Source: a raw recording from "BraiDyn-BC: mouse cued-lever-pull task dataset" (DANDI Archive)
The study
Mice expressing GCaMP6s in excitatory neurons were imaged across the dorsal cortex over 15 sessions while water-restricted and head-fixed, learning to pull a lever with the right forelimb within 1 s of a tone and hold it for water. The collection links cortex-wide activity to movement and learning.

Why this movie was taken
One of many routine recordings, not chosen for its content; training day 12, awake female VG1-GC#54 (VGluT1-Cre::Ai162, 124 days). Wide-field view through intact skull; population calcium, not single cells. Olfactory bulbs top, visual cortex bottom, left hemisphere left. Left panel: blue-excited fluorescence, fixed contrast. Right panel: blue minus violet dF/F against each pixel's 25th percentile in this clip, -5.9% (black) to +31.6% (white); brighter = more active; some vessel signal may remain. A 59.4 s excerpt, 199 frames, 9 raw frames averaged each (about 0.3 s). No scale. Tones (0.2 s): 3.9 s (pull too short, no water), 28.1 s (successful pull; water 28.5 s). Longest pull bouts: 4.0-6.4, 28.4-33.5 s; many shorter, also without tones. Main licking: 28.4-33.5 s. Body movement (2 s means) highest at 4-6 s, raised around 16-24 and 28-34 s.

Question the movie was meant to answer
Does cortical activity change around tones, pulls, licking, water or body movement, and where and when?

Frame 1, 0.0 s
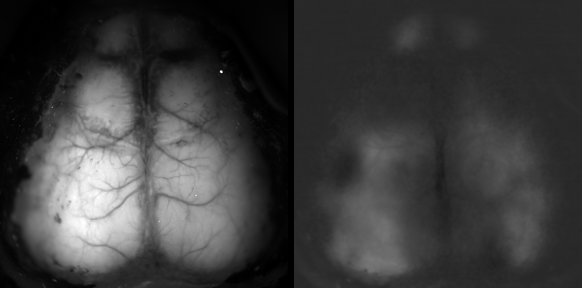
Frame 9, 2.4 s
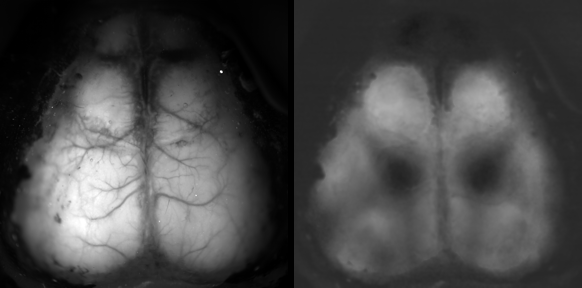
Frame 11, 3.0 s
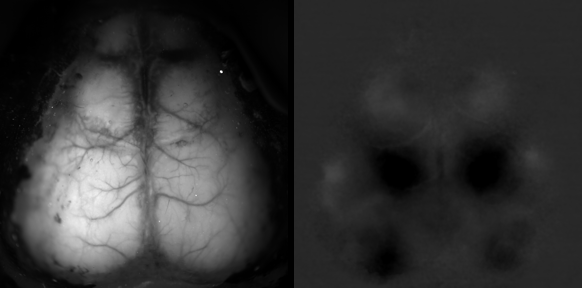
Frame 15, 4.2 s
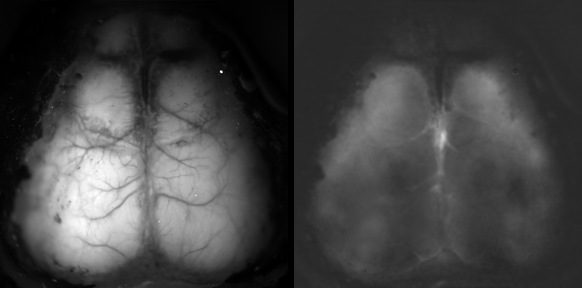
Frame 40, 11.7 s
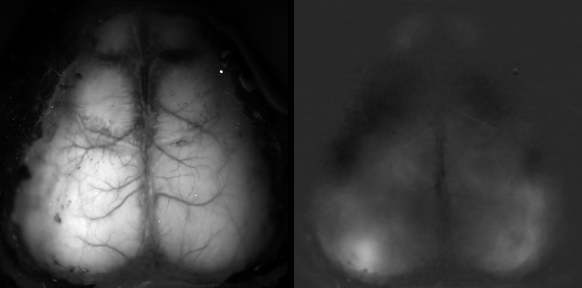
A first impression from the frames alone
Two frontal bursts about 0.9 s apart before the tone have different maps. The frames show a first burst filling frontal, midline and lateral cortex at 2.4 s, collapse by 3.0 s, then a second burst at 3.3 s confined to an oblique anterolateral frontal band that continues toward lateral cortex, with body maps and visual cortex at the bottom of the scale. The second is therefore not simply a rebound of the first. It is mirrored and comes about 0.6 s before the tone, with no recorded pull or lick. Anterolateral motor cortex is linked to licking and action preparation in other mouse work, so expectation or a subtle orofacial movement is plausible. A spontaneous rhythm near 1 Hz in quiet waking is another guess.

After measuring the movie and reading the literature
Two different frontal flashes before one tone
Once in six one-minute recordings, a waiting mouse's cortex produced a broad flash and then, about a second later, a flash limited to the outer front strip on both sides; the second looks like this mouse's licking pattern, but no lick was recorded at that moment and the cause is untested.

The cause of this event is untested: the face video and full-rate frames that would decide it were not available. What is seen is one pair of frontal bursts in one of six one-minute movies.

The mouse was waiting; a pull during the 3-4 s wait restarts the clock. At 2.4 s anterolateral frontal cortex reached 17.9%, together with medial frontal and lateral cortex. By 3.0 s it was at 2%. At 3.3 s the anterolateral strip alone returned to 14.2%, while medial frontal rose 1% and body and visual areas did not rise. The rises correlate at 0.21; the first burst correlates at 0.84 with a later one at 56.1 s, though that one shares 0.61 with the second burst too. Both bursts are in uncorrected blue images without motion. Averaging may blur their width but would not create two maps. Visual cortex peaked first, and anterolateral cortex was already rising at 1.2 s.

The second burst resembles licking in this mouse. In three sessions the outer frontal strip is selectively brighter around licks, beyond all 180 circular shifts, and regression assigns this to licks, not pulls. Maps from licks without pulls match the second burst (0.65, 0.58) better than the first (0.21, 0.19) in the two sessions that allow it. Licks were recorded 0.9 s later.

The evidence against is substantial. No lick was recorded at 3.3 s. Focal rises lie near licks in 18 of 22 cases, but exceed chance in only one of three sessions, and three of six in this movie have no lick nearby. Lick-onset maps separate the bursts clearly in one session of three and point the wrong way in another. I therefore hold the lick account at about 50%.

The broad flash has no known trigger: of seven others, five were near a pull, as chance predicts. I withdraw the claim that it belongs to quiet waiting. Tone expectation as a rule fails: 0 of 15 other tones, 11 in this mouse, show the strong anterolateral predominance. A 1 Hz rhythm is unsupported. Interictal-like GCaMP events share size, symmetry and spacing; the source authors say their mice lacked them, and 0.3 s frames cannot settle it.

The nearest opened paper, PMC8285666, already shows broad delay activity with a focal ALM component in delayed licking. What remains is one single-trial sequence in a lever task. The useful test is whether focal anterolateral bursts in this dataset carry tongue or jaw movement at full frame rate.

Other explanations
1) Expectation of the tone. The task requires a 3-4 s wait restarted by pulls; anterolateral predominance precedes both tones of this clip. Against: 0 of 15 other tones, 11 of them in this mouse; a lick at 27.4 s confounds the second. About 8% as a rule; a one-off preparation cannot be excluded.
2) Spontaneous focal frontal activation with no movement. For: three lick-free focal rises in the same clip. Against: session-level lick link. About 15%.
3) One longer anterolateral activation from 1.2 s with a broad wave laid over it. For: early rise resembles burst 2 (r=0.52 f6-f4; 0.28 f7-f4), signal stays up until the tone. Against: it falls to 2% at 3.0 s. About 12%; compatible with the lick account.
4) Interictal-like GCaMP events (PMC5604087). For: >10%, brief, bilateral, largest anterolaterally, refractory about 0.5-1 s. Against: the source authors state their mice showed no such events. Width cannot be measured at 0.3 s. About 10%, mainly burst 1.
5) Rhythm near 1 Hz. Against: one pair in six movies, different maps. About 3%.
6) Blood flow, motion, lamp or display. Against: present in raw blue, no shift, map-specific. About 2%.

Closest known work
Nearest: PMC8285666 (passages opened), widefield mouse cortex in delayed licking. Delay activity is widespread and largely explained by preparatory movements, leaving focal ALM activity. Same: a broad and a focal ALM-like component while waiting. Differs: trial averages, cued licking, no spontaneous pair. Left as new: only one single-trial broad-then-focal sequence before a tone in a lever task.
PMC7332290 (passages opened): mice withholding licks; ALM signal covaries with tongue movement. Same map-to-licking link; no doublets in passages seen.
PMC10255067 (passages opened): ALM units around spontaneous licking and forelimb pulls; one site, no maps.
PMC9671502 (passages opened): widefield before self-initiated lever pulls; motor cortex inhibition from about 5 s before. No frontal pairs in passages seen.
PMC5604087 (passages opened): aberrant events of similar size, symmetry and spacing; high incidence in Emx1/Ai93 lines. Ai162 did not appear in the passages seen.
PMC11136495 (abstract opening only): repertoire of cortical activation motifs.

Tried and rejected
Rejected: motion, saturation, lamp or violet subtraction as the source of the bursts; identical maps; general pre-tone anticipation (0 of 15); recurring pairs (0 of 5 movies); pulling as the source of the anterolateral pattern (regression near 0; lick-free pulls in main r=-0.14, n=13).
Withdrawn from my first report: that broad flashes belong to quiet waiting. 5 of 7 others lie within 0.6 s of a pull, but chance gives about the same, so their trigger is unknown.
Came out weak: lick-onset maps and event-level lick proximity.
Limits: ROIs set by eye and scaled roughly to other mice; lick and pull times come from the rounded caption; burst 2 is one frame of template; full-rate frames and face video not available.

